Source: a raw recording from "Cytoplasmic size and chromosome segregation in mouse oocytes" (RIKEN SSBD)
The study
The authors artificially decrease or increase the cytoplasmic size of mouse oocytes, film controls alongside, and test whether cytoplasmic volume matters for the meiotic spindle and chromosome segregation.

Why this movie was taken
It is one of many live confocal recordings of oocytes in meiosis I, made to compare cells of different cytoplasmic size. Whether this oocyte is halved, doubled or a control was not recorded, nor was its stage at the first frame. Left panel: fluorescence, a maximum projection of 11 planes 4 µm apart. The archive names no markers; green (EGFP channel) is probably spindle microtubules and magenta (mCherry channel) probably chromosomes, both inferred. Right panel: transmitted light, middle plane only. 200 frames, about 5.04 min apart, 0 to 1003 min; field 53 µm, so the whole cell may not be in view. Jumps of the whole field are probably the microscope re-centring. Images are smoothed, with gamma 0.8 and fixed contrast per channel; bleaching is uncorrected. 20 frames are missing and appear black. The projection hides depth.

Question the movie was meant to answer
How do the spindle and chromosomes behave over time during meiosis I, and does this depend on cytoplasmic size?

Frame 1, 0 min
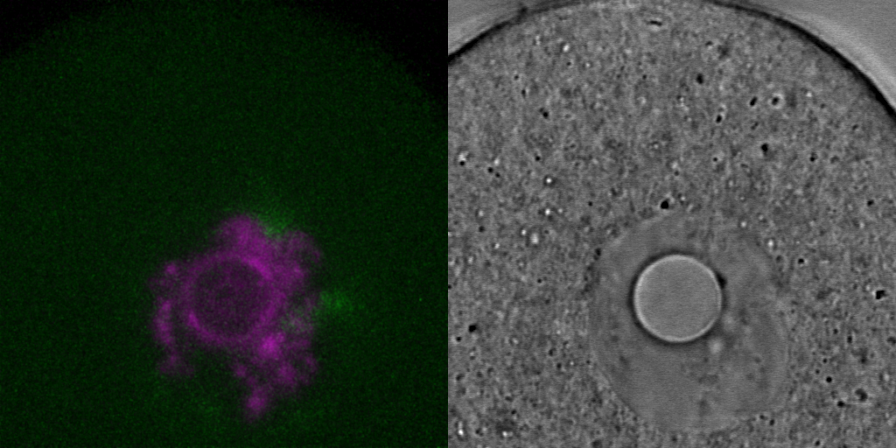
This is a fully grown mouse oocyte still in prophase I, a large cell that has stored its cytoplasm and holds its paired homologous chromosomes inside a big nucleus, the germinal vesicle. In transmitted light the nucleus is a smooth, organelle-free territory about 23 µm across within granular cytoplasm, so the nuclear envelope probably still keeps organelles out. Inside it sits one round, compact nucleolus. The probable chromosome marker rings that nucleolus and extends into clumps around it, resembling the "surrounded nucleolus" arrangement that in other work marks transcriptionally silent oocytes able to resume meiosis. No separate bivalents can be made out.

The presumed microtubule marker is mostly diffuse, with weak patches beside the chromatin near the nuclear edge. These are probably perinuclear microtubule-organizing centres. There is no spindle yet.

Normally, Cdk1 activation breaks down the nucleus, and chromosomes condense while many acentriolar organizing centres build a spindle without centrosomes. The spindle becomes bipolar, aligns the bivalents, moves to the cortex, and homologues separate as a small polar body is expelled. The experiment asks whether cytoplasmic volume changes spindle assembly and the accuracy of segregation. Only part of this cell is in view, so its size group cannot be judged here.

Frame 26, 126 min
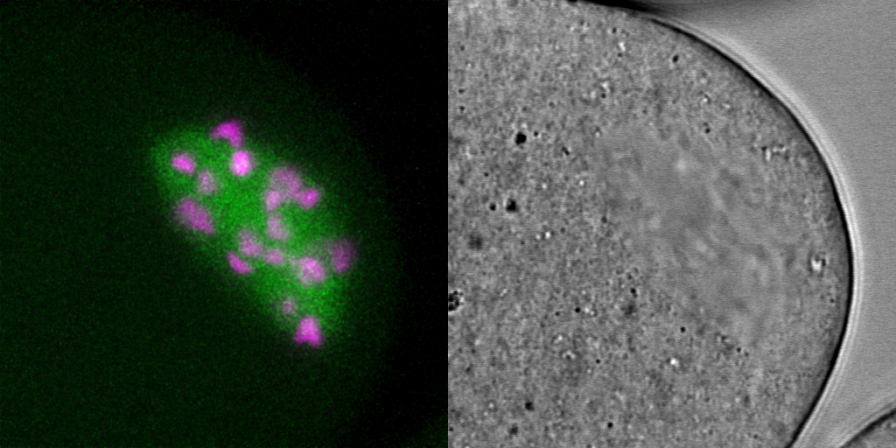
The oocyte has resumed meiosis, broken down its nucleus and entered prometaphase I. The nuclear outline became irregular at 60–66 min while the nucleolus persisted; both were still present at 71 min and gone by 76 min, and the chromosomes then condensed and gathered into a compact cluster. Cdk1 activity probably drove this by dismantling the lamina and pores and dispersing the nucleolus.

The presumed microtubule marker only began to rise there at about 86 min, was clear by 91–96 min and filled the chromosome region by 106 min. Nuclear breakdown probably exposes chromatin to tubulin and assembly factors, allowing Ran-GTP and organizing centres to promote microtubule growth.

The array is now an elongated mass about 30 µm long, off-centre near the cortex. Individual chromosome bodies, presumably bivalents, have spread along nearly its whole length with no metaphase plate, so stable biorientation is unlikely. The early perinuclear patches faded before breakdown, so their identity as organizing centres remains unconfirmed.

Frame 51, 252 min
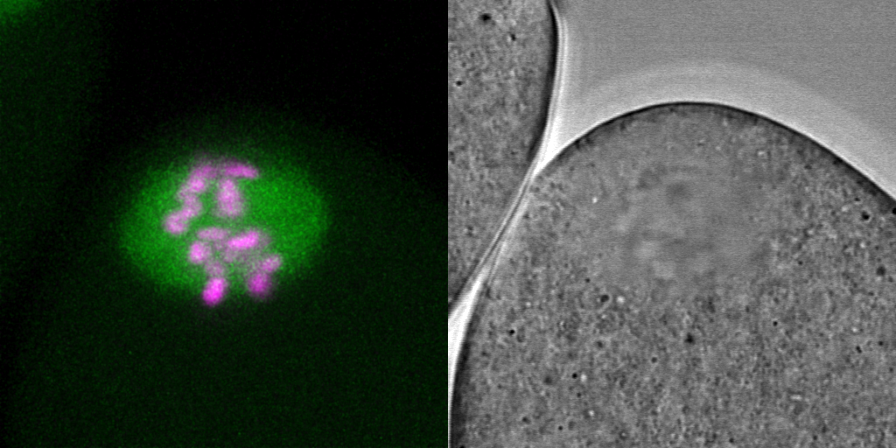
The oocyte now in the centre is a neighbour, not the cell described earlier. Condensed chromosomes with microtubule signal around them entered view in this neighbour at 181 min, both arrays were in view together at 197–202 min, and the field then settled on the newcomer. The original oocyte remains at the edge of view, and the two arrays should not be read as one shortening spindle.

Up to about 202 min, the original oocyte stayed in prometaphase: its bivalents moved mostly to the surface of the long array, some still at its ends.

The newly followed oocyte is assembling a bipolar spindle near its cortex. Its bivalents formed an open, ring-like arrangement at 212 min and by 252 min make a looser transverse band in a barrel about 24 µm long, leaving the ends chromosome-free. Several lie along the long axis, as if pulled toward opposite poles. Kinesins and kinetochore attachments probably drive this congression, but the band is still broad and uneven, so this is late prometaphase, not metaphase.

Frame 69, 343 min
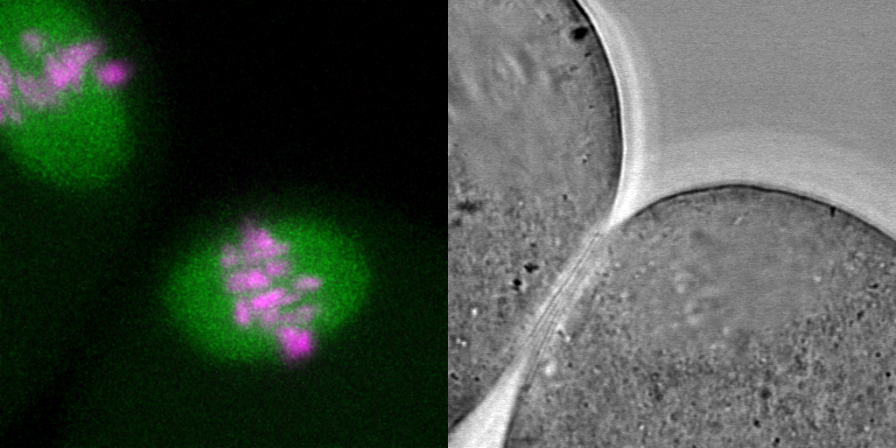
The followed oocyte holds a bipolar spindle and is sorting its bivalents toward the spindle middle, without yet settling into a tight metaphase plate. By 267 min they had left the open arrangement for a compact transverse band, but afterward the band loosened and tightened again, with individual bivalents straying toward either pole. Several now lie as parallel rods along the spindle axis, which fits homologous kinetochores being pulled toward opposite poles. Repeated displacement suggests attachments are still being adjusted, although spindle tilt could also change the projected band width.

The spindle stays about 22–25 µm long and near the cortex, so opposing forces seem balanced. No homologues separate; checkpoint inhibition of APC/C probably still protects cohesin and securin.

The neighbouring oocyte, the original one, has also gathered its bivalents across a broad array, with one bivalent at the array's edge. It had therefore advanced out of view; its return reflects cell movement and reframing, not new assembly.

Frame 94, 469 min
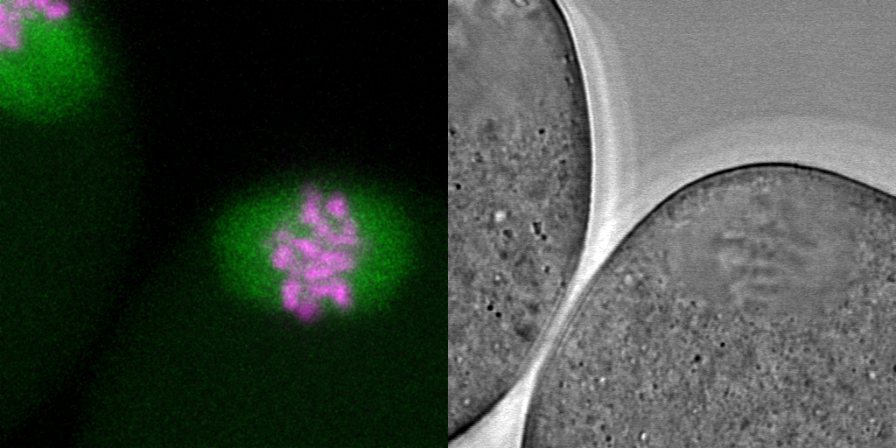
The followed oocyte remains in prolonged prometaphase I, with a bipolar spindle that gathers its bivalents but does not hold them in a stable plate. The bivalents were scattered across about 12 µm of the spindle at 353–363 min, drew into an 8 µm band by 393–403 min, then loosened as one strayed toward a pole at 428 min. They closed up again by 433–438 min and have since widened to span about 10 µm along a spindle still roughly 22 µm long.

This return to a wide band probably reflects uneven kinetochore pulling and attachment correction, although the spindle also turned by about 30° between 454 and 469 min, which can change the projected width. Parallel rods, visible in transmitted light too, suggest bivalents stretched along the axis. Two separating sets have not appeared, so anaphase cannot be claimed.

The neighbouring oocyte aligned its bivalents into a clearer row of parallel rods by 403 min, and more compactly by 449 min, suggesting near-metaphase biorientation. It too showed no separation before partly leaving view. As the original oocyte, it has now spent about 6.5 hours beyond nuclear breakdown, a normal wait in mouse meiosis I.

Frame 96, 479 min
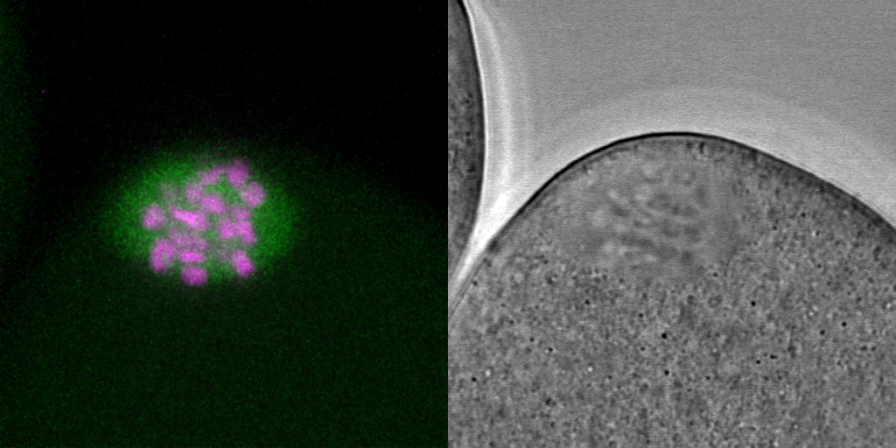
The followed oocyte now shows its bivalents widely dispersed over the spindle, but they have not formed the two separate sets expected in anaphase I. Between 469 and 474 min their spread along the long axis rose from roughly 10 to 14 µm, then changed little to 479 min, while the spindle's projected length shrank by about 2 µm. Roughly 20 bodies can be told apart, as expected for 20 intact bivalents and not for 40 separated homologues.

The spindle has probably tilted, so a thick, uneven plate is seen more face-on and rods pulled along the axis look like rounded bodies. The chromosome region, now almost as wide as it is tall, fits this, as does the shorter projected spindle, since anaphase would lengthen it. Real loss of alignment through unstable kinetochore attachments could contribute. Early homologue separation is not excluded, but the spread's stalling after one step argues against steady poleward movement.

The neighbour's chromosomes have left view, so its outcome is unknown.

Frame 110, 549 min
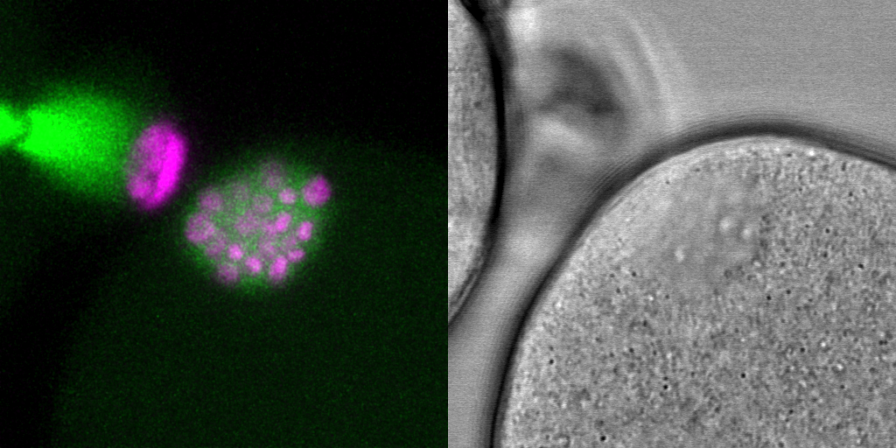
The neighbouring oocyte goes through anaphase I and is now expelling its first polar body. At 494 min a bulge rose from its cortex, and by 499–504 min a tight chromosome set about 10 µm across lay beneath that bulge at the cell's mid-plane outline. In other mouse oocytes the cortex protrudes only after anaphase has begun (PMC6168559), so separation probably started at about 480–494 min, just out of view. By 549 min the ring-like set, about 10 µm across, lies well beyond the outline, next to an out-of-focus body that fits a polar body. Behind it, the presumed microtubules form a dense, very bright bundle that narrows to a pinch about 16 µm away, probably where the cytokinetic ring is squeezing the central spindle. APC/C and separase presumably triggered separation; the sister set is not visible. As the original oocyte, it took about seven hours from nuclear breakdown to anaphase, a normal time.

The followed oocyte's spindle has rounded further, from about 20 to 18 µm, with bodies spread across it and no chromosome-free ends. This supports tilting toward an end-on view. Two sets are still not seen, but separation along depth would be hidden.

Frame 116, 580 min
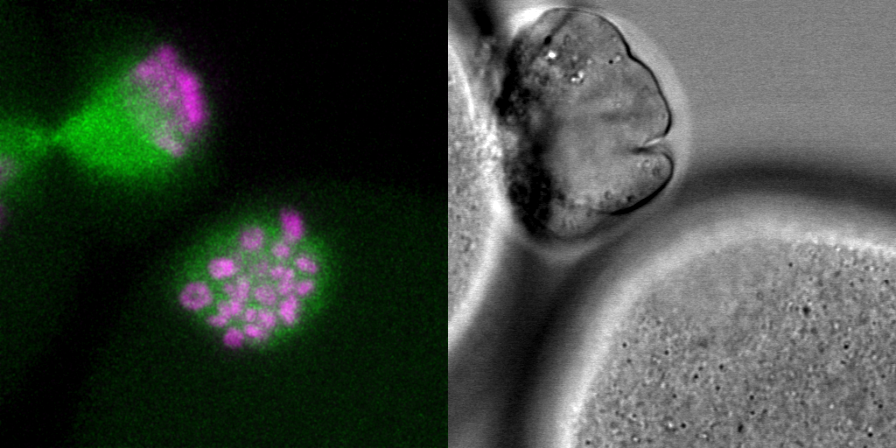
The neighbouring oocyte is closing off its first polar body. The presumed midzone microtubules have narrowed from a thick, very bright bundle to a fine, dimmer waist, with a broad cone still fanning toward the chromosomes. This fits an actomyosin ring compacting the central spindle toward a midbody while other microtubules depolymerize, although refocusing may add to the dimming. The waist lies at the base of a lobed body about 24 µm across, and the chromosome set lies inside that body, which strengthens the polar body reading. The body's folds and lobes change shape, probably through cortical contraction, but focus exaggerates this. The outer set loosens from a compact ring into a wider, hazier crescent. Faint chromosome signal beyond the waist from 570 min is probably its sister set, at the edge of view.

The followed oocyte still shows roughly 20 bodies across a rounded spindle, without visible separation. That persistence favours a plate of bivalents seen nearly end-on, still awaiting anaphase.

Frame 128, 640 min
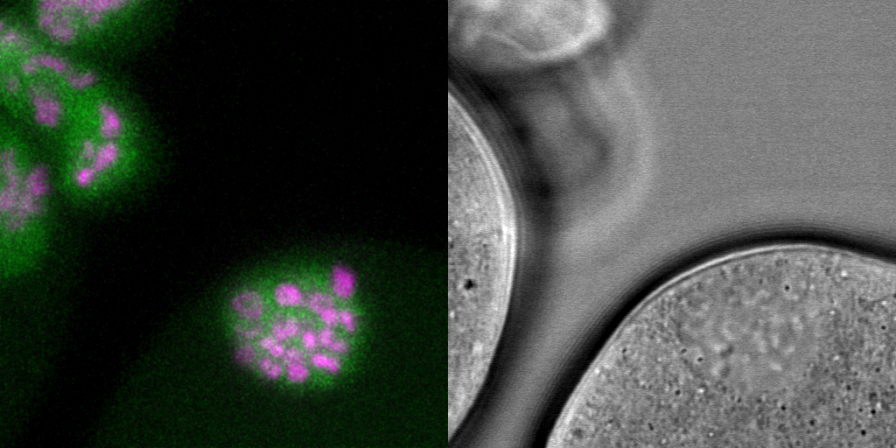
The neighbouring oocyte has left anaphase I and both chromosome sets seem to be reorganizing for meiosis II. The narrowed midzone was last clear at 580 min, and only a weak trace remained at 590 min. By 600 min the outer crescent had opened into separate condensed bodies around a diffuse microtubule mass in the probable polar body. The second set, also surrounded by microtubules, overlies the oocyte, supporting its reading as the sister set. Mouse oocytes normally skip interphase here: rising Cdk1 activity keeps chromosomes condensed while Ran-GTP and motors build a new spindle. No bipolar spindle is clear yet in either set, and another chromosome-bearing mass at the edge is unidentified.

The followed oocyte still has not separated its homologues. About 20 bodies, some ring-shaped as expected of bivalents, stay within 14 µm, and many sharpen together in the single transmitted plane, strongly supporting a plate seen nearly end-on. It now clearly lags the neighbour, perhaps through continued checkpoint signalling or later nuclear breakdown, which was not seen.

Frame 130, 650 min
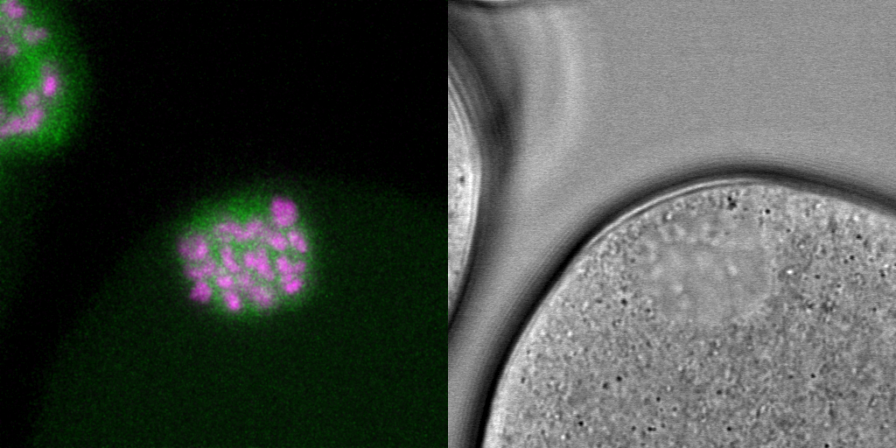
The followed oocyte still holds its homologues together in meiosis I, and its spindle is probably rocking slightly within a nearly end-on view. At 645 min a chromosome-free cap of presumed microtubules shows between the bivalents and the nearby cortex, as expected if one pole tips a little into profile. It persists, smaller, at 650 min, when several rounded bodies look more like rods. The spindle's projected length stays at 16–17 µm throughout, so the tilt is small. In transmitted light the sharpest bodies now line the cortical side of the organelle-poor spindle region, so the tilted plate probably crosses the focal plane there. Whether cortical actin forces or rotation of the whole oocyte tips the spindle cannot be told.

One large body stays at the cortical edge, apart from the main group. It may be a bivalent drawn toward a pole by unbalanced attachments, though tilt could exaggerate its offset. The chromosomes still span about 13–15 µm without forming two sets, so the rods alone do not show anaphase.

The neighbour's probable polar body keeps separate chromosomes around its microtubule mass as it leaves view.

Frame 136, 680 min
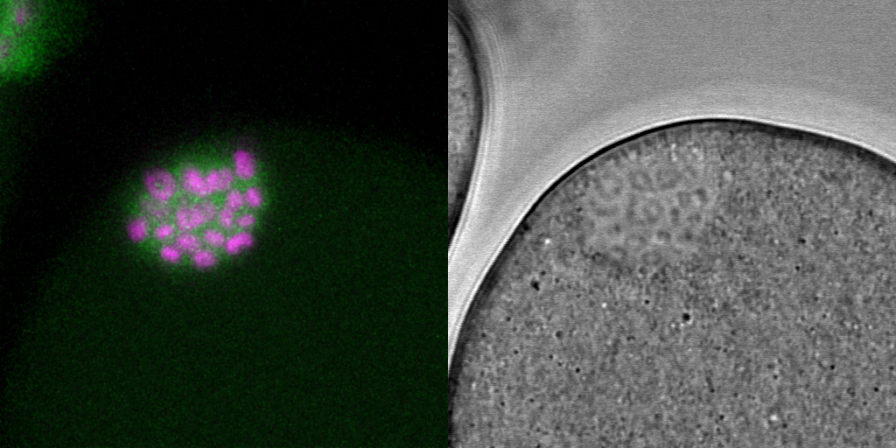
The followed oocyte remains in meiosis I with its homologues apparently still joined, and its bivalents now form a broad, well-spaced layer across the spindle. The chromosome-free microtubule cap shrinks after 655 min and is nearly gone by 680 min. In transmitted light, bivalents come to fill most of the organelle-poor spindle region instead of only its cortical side. The plate has probably rocked back toward an end-on view, though refocusing may contribute.

About 20 bodies spread over 14–16 µm with presumed microtubules between them, as expected when looking down a plate at bundles running along depth. One bivalent near the plate's edge is an open ring. Two chiasmata could hold homologues in a ring, but one stretched along the axis should look edge-on here, so chromosome arms splayed outward may be the better guess. The ring blurs around 665–675 min and sharpens again, so it probably shifted in depth or focus. The offset bivalent stays at the cortical edge. Neighbours keep their relative places, suggesting balanced forces, perhaps with anaphase still restrained by the checkpoint.

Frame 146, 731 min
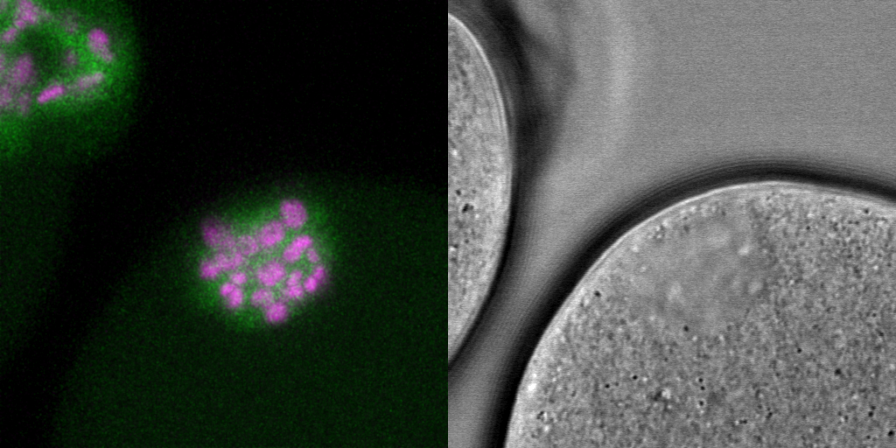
The followed oocyte remains held in meiosis I, with its homologues apparently still joined in a plate seen nearly end-on. About 20 bodies keep their relative places across 14–15 µm, including the offset bivalent on the cortical side. The ring-shaped bivalent hazes from 691 to 716 min and reopens as a ring at 721 min. This recurring blur across one part of the plate fits small changes in tilt or focus, not repeated loss of attachment. The oocyte already had condensed chromosomes within microtubule signal at 181 min, so it has spent over 9 hours beyond nuclear breakdown. That is past the 7–9 hours reported for anaphase in other mouse oocytes (PMC6168559); continued checkpoint restraint of APC/C is possible, but arrest is unproven.

The neighbour's probable polar body returns by 731 min with condensed, separate chromosomes, some rod-like, around a hollow poor in presumed microtubules. Its bright signal is now diffuse or peripheral. No bipolar spindle is evident, so its microtubules probably remain disorganized, as in many polar bodies.

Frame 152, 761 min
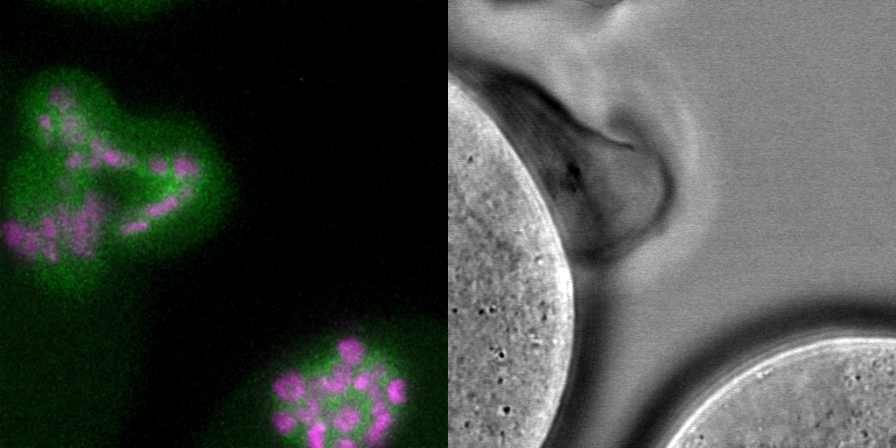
The followed oocyte still shows no homologue separation: about 20 bodies keep their relative places over roughly 15 µm, with the offset bivalent still on the cortical side. The plate hazes at 741 min, then at 751–756 min several bivalents sharpen into rings together, in transmitted light too. Shared clarity points to tilt or focus rather than condensation, and so many rings seen at once fit chromosome arms splayed around the spindle axis in a plate viewed end-on. By 761 min part of the plate is out of view.

The neighbour's probable polar body is now nearly complete in view, about 25 µm across, folded and two-lobed against the oocyte. Its condensed chromosomes extend into both lobes around the hollow, while the presumed microtubules stay diffuse. This supports failure to organize a spindle, probably without effective congression. A hazy band of rods overlying the oocyte's edge is probably the retained sister set; its band form could be an early meiosis II plate, but no bipolar spindle is clear.

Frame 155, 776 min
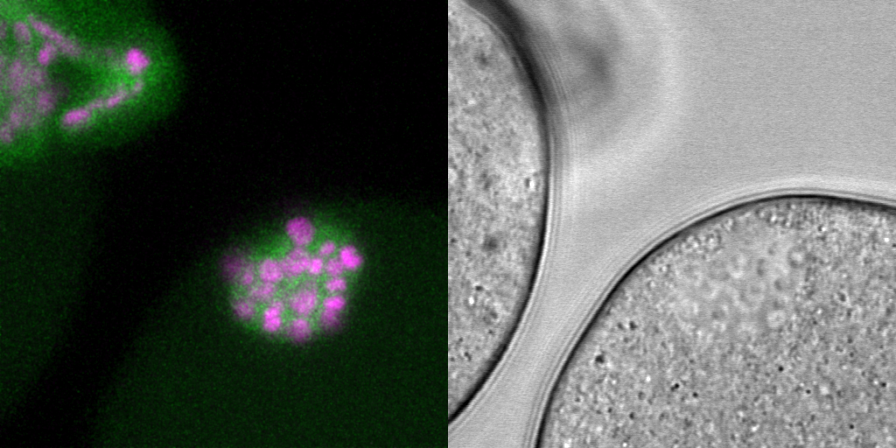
The followed oocyte still has its homologues together in one plate, now at least 9.9 hours after nuclear breakdown. With the whole group back in view, about 20 bodies fill an area of roughly 15–16 by 14–15 µm. Their relative positions match those at 761 min, including the offset bivalent on the cortical side, so no bivalent has visibly been corrected or pulled away. Presumed microtubules fill the gaps between them, as expected looking down the spindle axis. One body at the plate's edge has dimmed to a haze while several on the opposite side have become sharper and brighter. That fits a small tilt or a shift in the imaged depth, not chromosome loss or condensation. The wait now looks increasingly prolonged, but checkpoint arrest is still only a guess, and separation along depth could be missed.

The neighbour's probable polar body keeps its chromosomes in strands lining the microtubule-poor hollow, still without a spindle. The retained set beside it remains hazy, so a meiosis II plate is unconfirmed.

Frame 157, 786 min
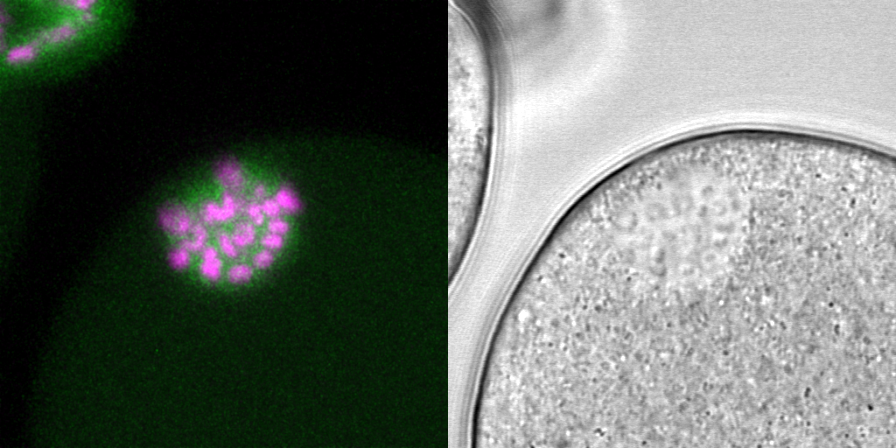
The followed oocyte still shows no homologue separation: about 20 bodies keep their relative places, and their spread stays near 16–17 by 15 µm, so no steady poleward movement has begun. The edge bivalent that had dimmed to a haze opens into a clear ring at 781 min and blurs again by 786 min, confirming that it was never lost. The offset bivalent also hazes by 786 min, while those deeper in the cell sharpen and brighten, in transmitted light too. The spindle has probably tilted slightly or shifted in depth; with planes 4 µm apart, a bivalent can dim simply by lying between them.

Several sharpened bodies now look oblong or paired. They are probably bivalents seen a little more from the side, with homologues pulled apart but still joined. The first moments of anaphase along depth cannot be excluded, but two sets are not visible.

The neighbour's probable polar body is leaving view with its chromosomes still condensed.

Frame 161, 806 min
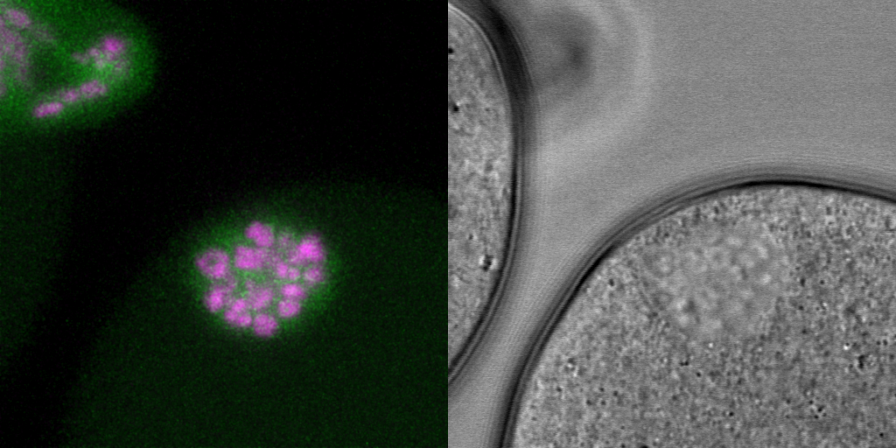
The followed oocyte still keeps its homologues in one plate, now at least 10.4 hours after nuclear breakdown, and the possible start of anaphase raised at 786 min has gained no support. The oblong or paired bodies seen then did not draw apart. By 791 min most looked rounded again, while the ring-shaped bivalent reopened and stayed open through 806 min. The offset bivalent sharpened and now lies nearer the group, whose spread has eased from about 17 to 15 µm. Bivalents deeper in the plate meanwhile became hazier. This exchange of clarity fits a small tilt back or a shift in depth; the transmitted outline also changes focus by 806 min. Real congression of the offset bivalent is possible but not needed to explain it. Securin and cohesin are probably still protected, though the cause of the delay cannot be read here.

The neighbour's probable polar body, again more fully in view, still has condensed chromosomes around its hollow and no spindle.

